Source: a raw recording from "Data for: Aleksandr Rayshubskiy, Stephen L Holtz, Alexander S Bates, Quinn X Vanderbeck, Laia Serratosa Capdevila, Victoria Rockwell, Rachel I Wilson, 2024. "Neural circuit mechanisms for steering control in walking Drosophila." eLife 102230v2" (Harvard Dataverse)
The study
The authors examine neural circuits for steering in walking Drosophila. This part of the deposit holds 177 two-photon trials of the central complex, from four experimental and four control flies.

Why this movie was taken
It is one trial of that collection, apparently made to test how puffs meant to activate P-EN1 neurons affect E-PG compass neurons; it was not chosen for what it shows. From file labels only: GCaMP6f (calcium indicator) in E-PG neurons, and the ATP-gated channel P2X2 in P-EN1 neurons; controls lack the P-EN1 driver. The fly is alive, probably tethered on a ball; walking is not shown. Top: green, inferred GCaMP6f; magenta, red detector, source unknown. Bottom: green dF/F of the same field, black-red-yellow-white for 0 to 4.2, relative to each pixel's 20th percentile. Inferred puffs (presumably ATP; dose and site unrecorded) at 2.7, 15.7, 27.9, 40.2, 52.1 and 58.6 s. 250 frames, 0.2421 s each, 0 to 60.5 s. Each frame averages 3 volumes of 16 planes (nominal step 4 µm), so depths overlap. Smoothed, no motion correction: brain movement can change dF/F. The neuropil is not named; scale and orientation are unknown.

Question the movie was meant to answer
Does the calcium signal change in strength or position over the trial, and does any change relate to the puff times?

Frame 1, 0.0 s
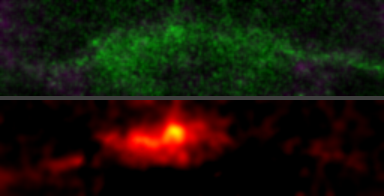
E-PG neurons are the fly's compass cells. Other work shows that their dendrites tile the ellipsoid body, a ring-shaped neuropil, and their axons run to the protocerebral bridge and the gall. Local excitation and broad inhibition normally confine their activity to one "bump", whose position tracks heading. P-EN1 neurons receive E-PG output in the bridge and project back to the ellipsoid body offset by about one sector, so stronger drive on one side, as during a turn, pushes the bump around. Flies do not naturally express P2X2, so ATP should depolarise mainly the P-EN1 cells carrying it; the test is whether the E-PG bump then moves or changes strength.

Before the first puff, the E-PG population already holds a localised patch of raised calcium. GCaMP6f fills a broad, arched neuropil with thin processes at its flanks, yet dF/F is high only from its middle toward one flank, peaking near the upper midline, while the other half stays near baseline. A single patch would fit a bump in the ellipsoid body, probably viewed obliquely, but overlapping depths prevent me from assigning the neuropil or a heading. Because each pixel is compared with its own low-activity level, the patch reflects more than dense labelling, although brain movement could contribute.

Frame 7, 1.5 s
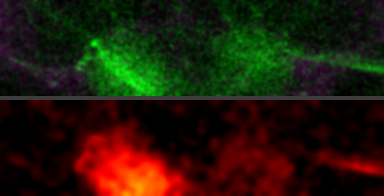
The E-PG activity moves by itself, more than a second before the first puff, so P2X2 activation of P-EN1 cannot explain it. Raised calcium leaves the upper midline for one flank within about a quarter second, then shifts more slowly down that flank, where it is cut off by the field edge. It weakens around 0.7 to 1.0 s and strengthens again by 1.5 s. A travelling patch that empties its old position is what a compass bump does, and the dim centre between two lobes fits a ring's hole. In other work, turning drives P-EN cells asymmetrically and shifts the bump this way; this fly may have turned, but walking is not shown.

The opposite lobe and its lateral process also rise faintly by 1.5 s. The neuropil's outline changes as well, especially in the first step, so brain movement or a depth shift could account for part of the jump.

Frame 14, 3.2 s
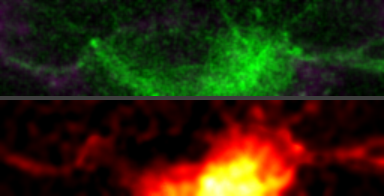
The E-PG bump relocates and strengthens just after the first puff at 2.7 s. Until then it stays on the first flank, and the opposite lobe's faint rise fades by about 1.9 s, so that rise did not start this move. Calcium on the old flank is already low in the puff frame. One frame later the opposite lobe and the lower tissue joining the lobes light up, and by 3.2 s activity there far exceeds the earlier patch, while the old flank is mostly dim. The old flank's bright edge stays in place, which argues against brain movement as the main cause.

In other work, ATP on P2X2-bearing P-EN1 cells in the bridge shifts the E-PG bump. Here P-EN1 input probably excited new E-PG sectors while shared inhibition suppressed the old ones. The dimming may have begun before the puff, however, and the bump also moves unprompted, so a coincidental or startle-driven turn remains possible.

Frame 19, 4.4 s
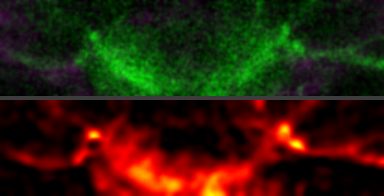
The E-PG bump keeps strengthening after the puff, then returns toward the flank it left. Calcium in the second lobe peaks about 0.7 to 0.9 s after the puff and falls from 3.9 s. By 4.1 s the remaining activity is concentrated in the lower joining tissue, and at 4.4 s the original flank brightens while the second lobe dims. This handover suggests movement around the compass rather than fading in place.

As the puff's drive wanes, heading inputs or a turn could be pulling the bump back; without walking data I cannot separate these. GCaMP6f's decay probably blurs the old and new positions, making the bump look broad.

Two spots on the second lobe's outer rim, probably E-PG neurite bundles, brighten by 3.4 s and trail the lobe's activity by about a quarter second, perhaps through slower calcium clearance. The brain itself lurches at 4.4 s, by about 5% of the field's height, and carries the rim landmarks on both sides with it. This exaggerates the matching spot's rise on the original flank, but can hardly produce opposite changes in the two lobes.

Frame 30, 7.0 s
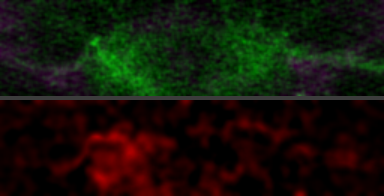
The E-PG bump completes its return to the flank it held before the puff, then fades there. By 4.9 s, about two seconds after the puff, calcium in that flank is near its peak, the second lobe has dropped close to baseline, and the joining tissue stays active mainly on the flank's side. The flank stays strong to about 5.8 s, then weakens to a faint patch by 7.0 s without another lobe taking over. With no puff in this interval, the return suggests that the displacement was temporary and that heading inputs, or a turn, reset the position.

The fade is a loss of strength, not a visible shift. In other work E-PG bump amplitude varies with turning speed, rises when flies are more active and depends partly on P-EN output [PMC5440168], so this fly may have slowed; waning P-EN1 drive or post-puff inhibition are alternatives. GCaMP6f decay would slow the apparent fall, and activity could have left the cropped field.

The second lobe's rim spots fade over the same second as the brain settles back from its lurch, so both slower calcium clearance and movement may have shaped their decline.

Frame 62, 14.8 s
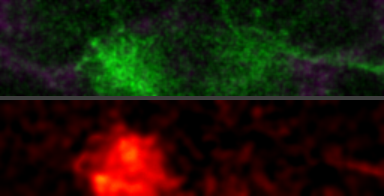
The E-PG population goes quiet, then rebuilds a bump that moves without a puff. By 8.3 s its calcium has fallen to near baseline across the visible neuropil, and it stays there through 10.9 s. The lobes keep their outlines, so loss of focus is unlikely to explain the silence, though activity could lie outside the cropped field. The original flank rises weakly at 12.1 s and holds a strong bump by 12.9 to 13.1 s, then the bump leaves. At 13.6 s a small focus sits near the upper midline, at 13.9 s a weak arch reaches into the second lobe, and at 14.1 s that lobe outshines the flank. By 14.8 s the flank is strong again, about a second before the second puff.

ATP delivery therefore isn't needed for large swings in strength or for a brief visit to the second lobe. The passage over the upper midline looks like a bump pushed around the ring, probably by a turn; how it came back is less clear, since both sides are faint in between. Resumed walking is a plausible cause of the rebuilding, and visual or other heading cues could restore the bump near its old position.

The lateral process on the second lobe's side brightens with the flank at 13.1 and 14.8 s, probably reflecting calcium in E-PG neurites.

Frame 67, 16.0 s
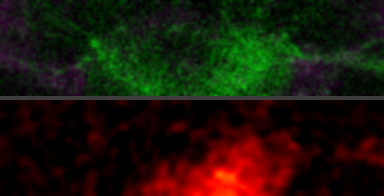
The E-PG bump again moves to the second lobe around a puff, but it starts to weaken beforehand. Calcium in the original flank falls steadily from 14.8 to 15.3 s, and by 15.6 s the weakened activity forms an arch reaching over the upper midline. Around the 15.7 s puff the flank nearly empties. At 15.8 s the upper midline and upper second lobe are active, and one frame later strong calcium fills that lobe and the lower joining tissue. This continuous path suggests travel around a ring, and the flank's rim spot stays put, arguing against brain movement.

Landing where the first puff sent it, and strengthening so abruptly, fits a fixed group of P2X2-bearing P-EN1 cells exciting the same E-PG sectors. The earlier dimming cannot come from this puff, and the arch's start is too close to it to order securely; a spontaneous turn may have begun the move, with P-EN1 drive probably completing or amplifying it.

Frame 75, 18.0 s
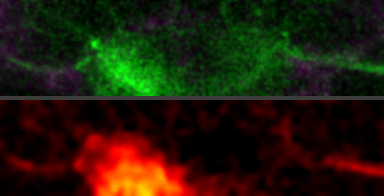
The E-PG bump repeats its post-puff sequence: it strengthens in the second lobe, then returns to the flank it left. Calcium in that lobe and the lower joining tissue peaks by 16.8 s, about a second after the puff. By 17.3 s the joining tissue holds two peaks, one toward each lobe; activity then weakens and leans toward the original flank at 17.7 s, and by 18.0 s that flank is strong and the second lobe near baseline. The similar timing after both puffs favours a temporary P-EN1-driven displacement that heading inputs then correct, though the fly could have turned both times.

This bump appeared to leave over the upper midline and returned through the lower tissue, so it may have circled the ring. The two peaks could be old and new positions blurred by GCaMP6f decay.

The second lobe's rim spots brighten with it again and outlast it briefly, which supports real calcium in E-PG neurites over a depth shift alone.

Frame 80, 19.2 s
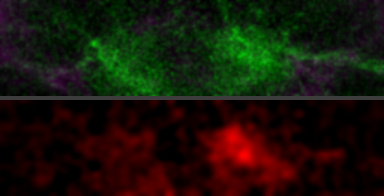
The E-PG bump changes sides again, this time more than two seconds after the puff and with no new one. Calcium in the original flank peaks at 18.2 s, spreading up toward the upper midline, then collapses to near baseline by 19.0 s. The upper second lobe begins rising faintly at 18.5 s, matches the fading flank at 18.7 s, and dominates by 19.2 s, though far below its puff-related peaks.

No strong activity bridges the lobes, so this looks more like a handover than the earlier sweep. A quick turn passing between frames, or a jump in which new sectors win through shared inhibition, could both do this; GCaMP6f decay probably explains the overlap. The flank's rim spot holds its place, so brain movement is an unlikely cause.

Occupying the second lobe therefore does not require a puff, which weakens my argument that landing there points to P-EN1 activation; the strength after puffs remains more distinctive. Delayed effects of the puff cannot be excluded.

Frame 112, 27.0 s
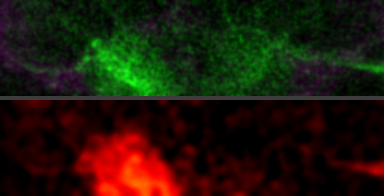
The E-PG bump changes sides twice without a puff, goes quiet, then returns strongly to its original flank. From the upper second lobe it slides to that lobe's lower part by 19.7 s, spreads as a weak band through the joining tissue at 19.9 s, and is back in the flank, moderately, by 20.4 s. Since it left the flank for the upper second lobe about two seconds earlier, this return through the lower tissue may complete a slow circuit, perhaps during sustained turning. The flank fades almost to baseline at 21.4 s; a quarter second later activity stands in the upper second lobe and toward the upper midline, so that second change may be a quick move or a jump. Activity is near baseline at 23.1 s, faint in both lower lobes at 24.3 s with no clear winner, and low again at 25.8 s, so inputs sustaining the bump were probably weak; the fly may have paused.

By 27.0 s the flank holds a strong, confined bump, about 0.9 s before the third puff, as it did before the second. Resumed walking and stable heading cues could explain the repeat, and both puffs thus begin from a similar state. The lateral process beyond the second lobe also brightens, as at 14.8 s, which makes calcium in E-PG neurites more plausible.

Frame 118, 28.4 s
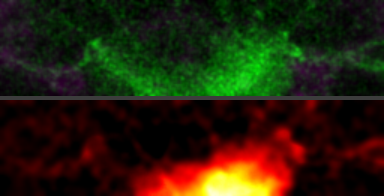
The E-PG bump moves into the second lobe around a puff for the third time, this time through the lower joining tissue. The original flank stays strong until 27.5 s, then falls sharply by 27.7 s as the lower second lobe rises faintly. In the 27.9 s puff frame only weak activity remains, low in the flank and joining tissue; by 28.2 s two peaks occupy that tissue, and by 28.4 s the second lobe side is very strong. The second puff's move seemed to go over the upper midline, so the destination repeats but the route may not, fitting P-EN1 drive to particular E-PG sectors more than one fixed turn.

The flank again dims before the puff. A spontaneous turn could explain this, but so could a puff time inferred slightly late, so the order isn't secure. The surge afterward remains the best evidence for P2X2 activation.

The lateral process beyond the second lobe divides in two. Its lower branch fades with the original flank while its upper branch brightens with the second lobe, as if separate E-PG neurites serve sectors on the two sides.

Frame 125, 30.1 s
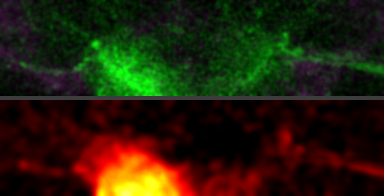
The E-PG bump completes the post-puff sequence a third time: it builds in the second lobe, weakens, then returns to the original flank. Calcium in that lobe peaks about 1.0 s after the puff and falls from 29.2 s. By 29.9 s two weaker peaks remain in the lower tissue, one toward each lobe; a frame later the flank is strong and the second lobe near baseline. The return again comes about two seconds after the puff, which strengthens the case for transient P-EN1 drive that restored heading inputs then override. A repeated turn remains possible.

This bump left and returned through the lower tissue, so it probably went out and back rather than circling, as it may have after the second puff. The midpoint could also be a jump, with one peak decaying as the other grows.

The second lobe's rim spots rise and fall with its bump. In the lateral process beyond it, the upper branch fades as the lobe does while the lower branch brightens as the flank takes over, which again suggests E-PG neurites of different sectors.

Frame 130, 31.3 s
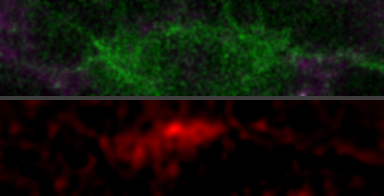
The E-PG bump leaves the original flank soon after returning, weakening as its activity shifts toward the upper midline without a new puff. Calcium in the flank holds to 30.4 s, drops sharply by 30.6 s, then fades more gradually. A small upper-midline focus appears at 30.6 s, joins the flank in an arch by 30.9 s, and is the strongest site by 31.1 s. By 31.3 s both are weaker, while the second lobe stays near baseline.

The connected arch favours a short slide around the ring, perhaps during a turn, with GCaMP6f decay leaving a trace in the flank. The overall loss of strength suggests weaker sustaining input, as after the first puff. The flank also emptied about three seconds after the second puff, so a delayed puff effect is possible, but similar changes occur long after puffs.

The rim spots on both sides fade and the upper rim becomes visible, as expected if calcium leaves E-PG sectors at the flanks for those at the top. Landmarks outside the ring shift sideways only slightly, so movement is unlikely to create the focus.

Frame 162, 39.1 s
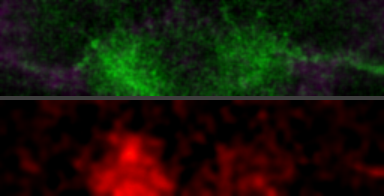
The E-PG bump swings between sides without a puff, then rebuilds in its original flank. It first slides back from the upper midline, and the upper flank is strong by 32.1 s. Calcium there is near baseline at 34.0 s, and at 34.5 and 36.4 s both sides are weakly active. The second lobe then takes over: its upper part brightens from 36.7 s and peaks at 37.2 s. By 37.7 s an arch reaches over the upper midline, at 37.9 s the arch is the main activity left, and by 38.4 s a faint patch sits in the upper flank. By 39.1 s the flank dominates again, about 1.1 s before the fourth puff, with only faint calcium opposite.

The connected arch suggests travel over the top of the ring, as a turn would produce; bouts of walking could account for the changes in strength. This unprompted visit stays in the upper second lobe, well above the sectors that light up after puffs and much weaker. Recurrent return to one flank suggests a preferred heading or stable cues.

The lower branch of the distant lateral process is active with the flank at 35.2 and 39.1 s, supporting real calcium in E-PG neurites.

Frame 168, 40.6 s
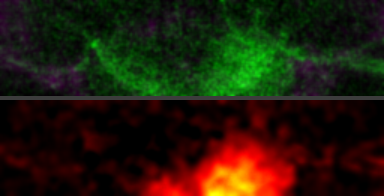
The E-PG bump jumps into the second lobe around a puff for the fourth time, from a similar starting state. Calcium in the original flank stays strong to 39.6 s, eases by 39.8 s and drops sharply at 40.1 s, too close to the inferred 40.2 s puff to order securely. At 40.3 s only weak activity remains low in the flank and joining tissue; one frame later the second lobe is very strong, with a smaller peak in the joining tissue.

The faint calcium opposite at 39.1 s is gone by 39.6 s, so the surge did not grow from it. P2X2-bearing P-EN1 cells probably excited the same E-PG sectors again while shared inhibition silenced the flank. Four matching surges make coincidental turns less likely, though a puff-evoked turn remains possible.

The lower branch of the lateral process stays active through 40.3 s, outlasting the flank. Slower calcium clearance in E-PG neurites could explain this.

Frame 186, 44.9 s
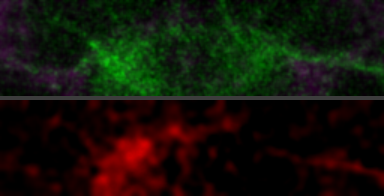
The E-PG bump builds in the second lobe again, but this time it stays longer and moves onward around the ring. Calcium in the lower joining tissue and second lobe is near its peak about 1.1 s after the puff. From about 42 s activity climbs the lobe; by 42.8 s the joining tissue has emptied and the bump sits higher in the second lobe, remaining strong to 43.5 s. At 44.2 s only a weak arch crosses the upper midline, and by 44.9 s the original flank is moderately active.

Together with its departure through lower tissue, this suggests a full circuit, perhaps from continued turning after P-EN1 drive displaced the bump. Landmarks outside the ring hold still throughout, so the upward move reflects a change in which E-PG sectors are active. A return after more than four seconds shows that the two-second recovery I emphasised is not fixed.

The lower branch of the lateral process is bright at 42.8 and 43.5 s while the flank is dark, so its E-PG neurites also carry calcium when the upper second lobe is active, not only when the flank is.

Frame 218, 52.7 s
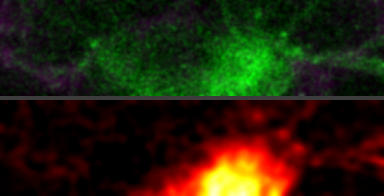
The E-PG bump surges in the second lobe for a fifth time, from a weaker and less settled state. After the return at 44.9 s, activity weakens across both lobes by 46.2 s, recovers moderately in the original flank at 47.6 s, then sits weakly in the upper second lobe at 48.8 s and over the upper midline at 50.1 s. It then wavers across the upper midline: toward the upper flank at 50.6 s, the upper second lobe at 51.3 s, and a weak arch between midline and lobe at 51.5 s. By 52.2 s, around the 52.1 s puff, the patch has crossed to the upper original flank, with a fainter remnant opposite. One frame later the second lobe is already bright, and at 52.7 s very strong calcium fills its lower part and spreads into the joining tissue, while the upper midline is dim.

The surge therefore reverses the bump's latest drift instead of continuing it. Reaching the same sectors from a weak, wandering bump favours P-EN1 drive onto particular E-PG sectors, although the last position before the surge was again on the original flank's side, so it does not show a wholly different start. The second lobe's rim spots brighten with it, and landmarks elsewhere hold still, so movement could hardly produce so large a local rise.

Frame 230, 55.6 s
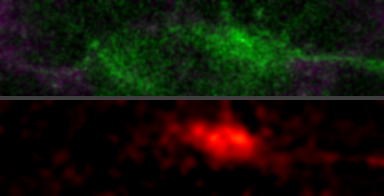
The E-PG bump peaks in the lower second lobe 0.7 to 0.9 s after the fifth puff, then slides up that lobe toward the upper midline. Calcium is near its highest at 53.2 s and drops steeply by 53.7 s. By 54.2 s the joining tissue is emptying; activity spreads up the second lobe at 54.7 s and is confined to its upper part, leaning toward the upper midline, by 55.6 s. The original flank stays near baseline. Recovery therefore doesn't always run back through the lower tissue: as P-EN1 drive wanes, heading inputs or a continuing turn can carry the bump the other way, as they may have done at 42.8 s.

The second lobe's rim spots brighten with the peak and fade by 54.7 s. The lateral process beside the silent flank also brightens at 53.2 and 53.7 s, as it did during earlier second-lobe peaks, so its E-PG neurites probably carry calcium linked to the opposite lobe. Landmarks outside the ring barely move, which makes the upward slide a real change in the active sectors.

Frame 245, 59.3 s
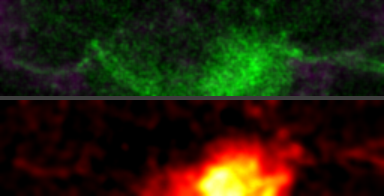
The E-PG bump first travels over the upper midline to the original flank, then surges in the second lobe after the sixth puff. At 56.4 s a continuous arch joins the two sides; by 56.9 s the second lobe is dark and the flank moderately active, spreading downward by 57.3 s. This favours travel around the ring over a jump, perhaps during a turn.

The flank weakens from 58.1 s and is at about half its earlier strength by 58.8 s, around the puff, while the second lobe is still dark. In the next quarter second it collapses as the second lobe lights up, so loss on one side and gain on the other coincide. By 59.3 s very strong calcium fills the lower second lobe and reaches into the joining tissue. A sixth surge at the same site strengthens the case for P2X2-driven P-EN1 input to particular E-PG sectors, with shared inhibition clearing the flank, although a puff-evoked turn remains possible. Rim spots and the opposite lateral process brighten too, as at earlier peaks, probably because E-PG neurites there share the lobe's calcium.

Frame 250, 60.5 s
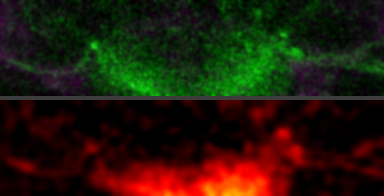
The E-PG bump peaks in the lower second lobe about 0.9 s after the sixth puff, then begins to move back toward the original flank as the trial ends. Calcium there is highest at 59.5 s, stays strong to 60.0 s, and drops sharply between 60.3 and 60.5 s. In that last step the lower original flank rises from near baseline, leaving a broad band through the joining tissue that is still strongest on the second lobe side. The opposite changes in the two lobes argue against brain movement. Waning P-EN1 drive probably lets heading inputs or a turn pull the bump back, with GCaMP6f decay blurring old and new positions; the movie stops before the return is complete.

The second lobe's rim spots follow its bump closely through the trial, but the lateral processes brighten with activity on either side and locate the bump less well.

All six puffs precede a strong surge at this site, reaching a dF/F of about 3.5 to 3.9, while the unprompted bumps before and between these responses never exceed about 0.6 there. P2X2-driven P-EN1 input explains this well, but excluding puff-evoked turning needs the control flies and walking data.

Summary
E-PG neurons hold heading as one patch of activity, the "bump". From other work, P-EN1 cells return E-PG output to the ellipsoid body with an offset, so unequal P-EN1 drive pushes the bump around [PMC5440168, PMC9477501], while shared inhibition keeps it single. The neuropil here, probably the ellipsoid body, is not confirmed.

E-PG calcium was already local at 0.0 s and moved to one flank before any puff. After the 2.7 s puff it surged in the opposite lobe and lower joining tissue, then was back by about 4.9 s. The population fell nearly silent from 8.3 to 10.9 s, yet rebuilt its bump in the original flank by 13.1 s and, after a brief excursion, again by 14.8 s. Surges in the second lobe followed the puffs at 15.7, 27.9, 40.2, 52.1 and 58.6 s, peaking about 0.7 to 1.2 s later. Between puffs the bump weakened, returned and changed sides unprompted, as at 14.1, 19.2 and 37.2 s, often sliding over the upper midline. The final return was incomplete at 60.5 s.

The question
Yes to the first part: E-PG calcium changes greatly in strength and position. On the second, all six puffs are followed by strong activity in the same lobe and joining tissue (3.2, 16.8, 28.4, 40.6, 52.7 and 59.3 s), even when the bump was weak and wandering beforehand (51.5 to 52.2 s). The lower second lobe reaches a dF/F of about 3.5 to 3.9 after each puff and at most about 0.6 outside these responses. This fits P2X2-bearing P-EN1 cells driving particular E-PG sectors. In two P2X2 trials of another fly, one lobe also gained calcium after all eleven puffs; in one trial from each of two control flies the bump moved, but not to a shared place after puffs. Unprompted changes (1.5, 14.8, 19.2 s) show that movement alone is not evidence of a puff effect; the repeated strength and site are. Cause remains unproven: dimming sometimes precedes the inferred puff, controls were few, and walking and ATP delivery are not shown. Brain movement is clear only around 4.4 to 4.9 s and cannot explain the opposite changes in the two lobes.

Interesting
The original flank dims before the second lobe surges: it is nearly empty by then at 15.8 to 16.0 s, and greatly reduced at 27.7 to 28.2 and 40.1 to 40.6 s; before the sixth surge it had only about halved (58.8 to 59.0 s). Inhibition may act before new excitation builds, or a turn or puff-timing error may intervene. The sequence is fairly clear, its cause is not. Faster imaging with recorded valve times, and blocking inhibitory ring neurons, would test this.

Recovery varies: about two seconds and through the lower tissue after the first three puffs, but over four seconds and by way of the upper second lobe and upper midline after the fourth and fifth. Heading cues or turning may set its timing and route. I am confident of the variation, and fairly confident of the upper route. Repeating puffs in darkness and with a fixed landmark, while tracking walking, would separate these.

E-PG activity nearly disappears (8.3 to 10.9 s), then rebuilds in its former flank. Heading may survive in weak activity or be restored by cues; activity outside the field is possible, so my confidence is moderate. Whole-ring imaging during stops in darkness would test this.

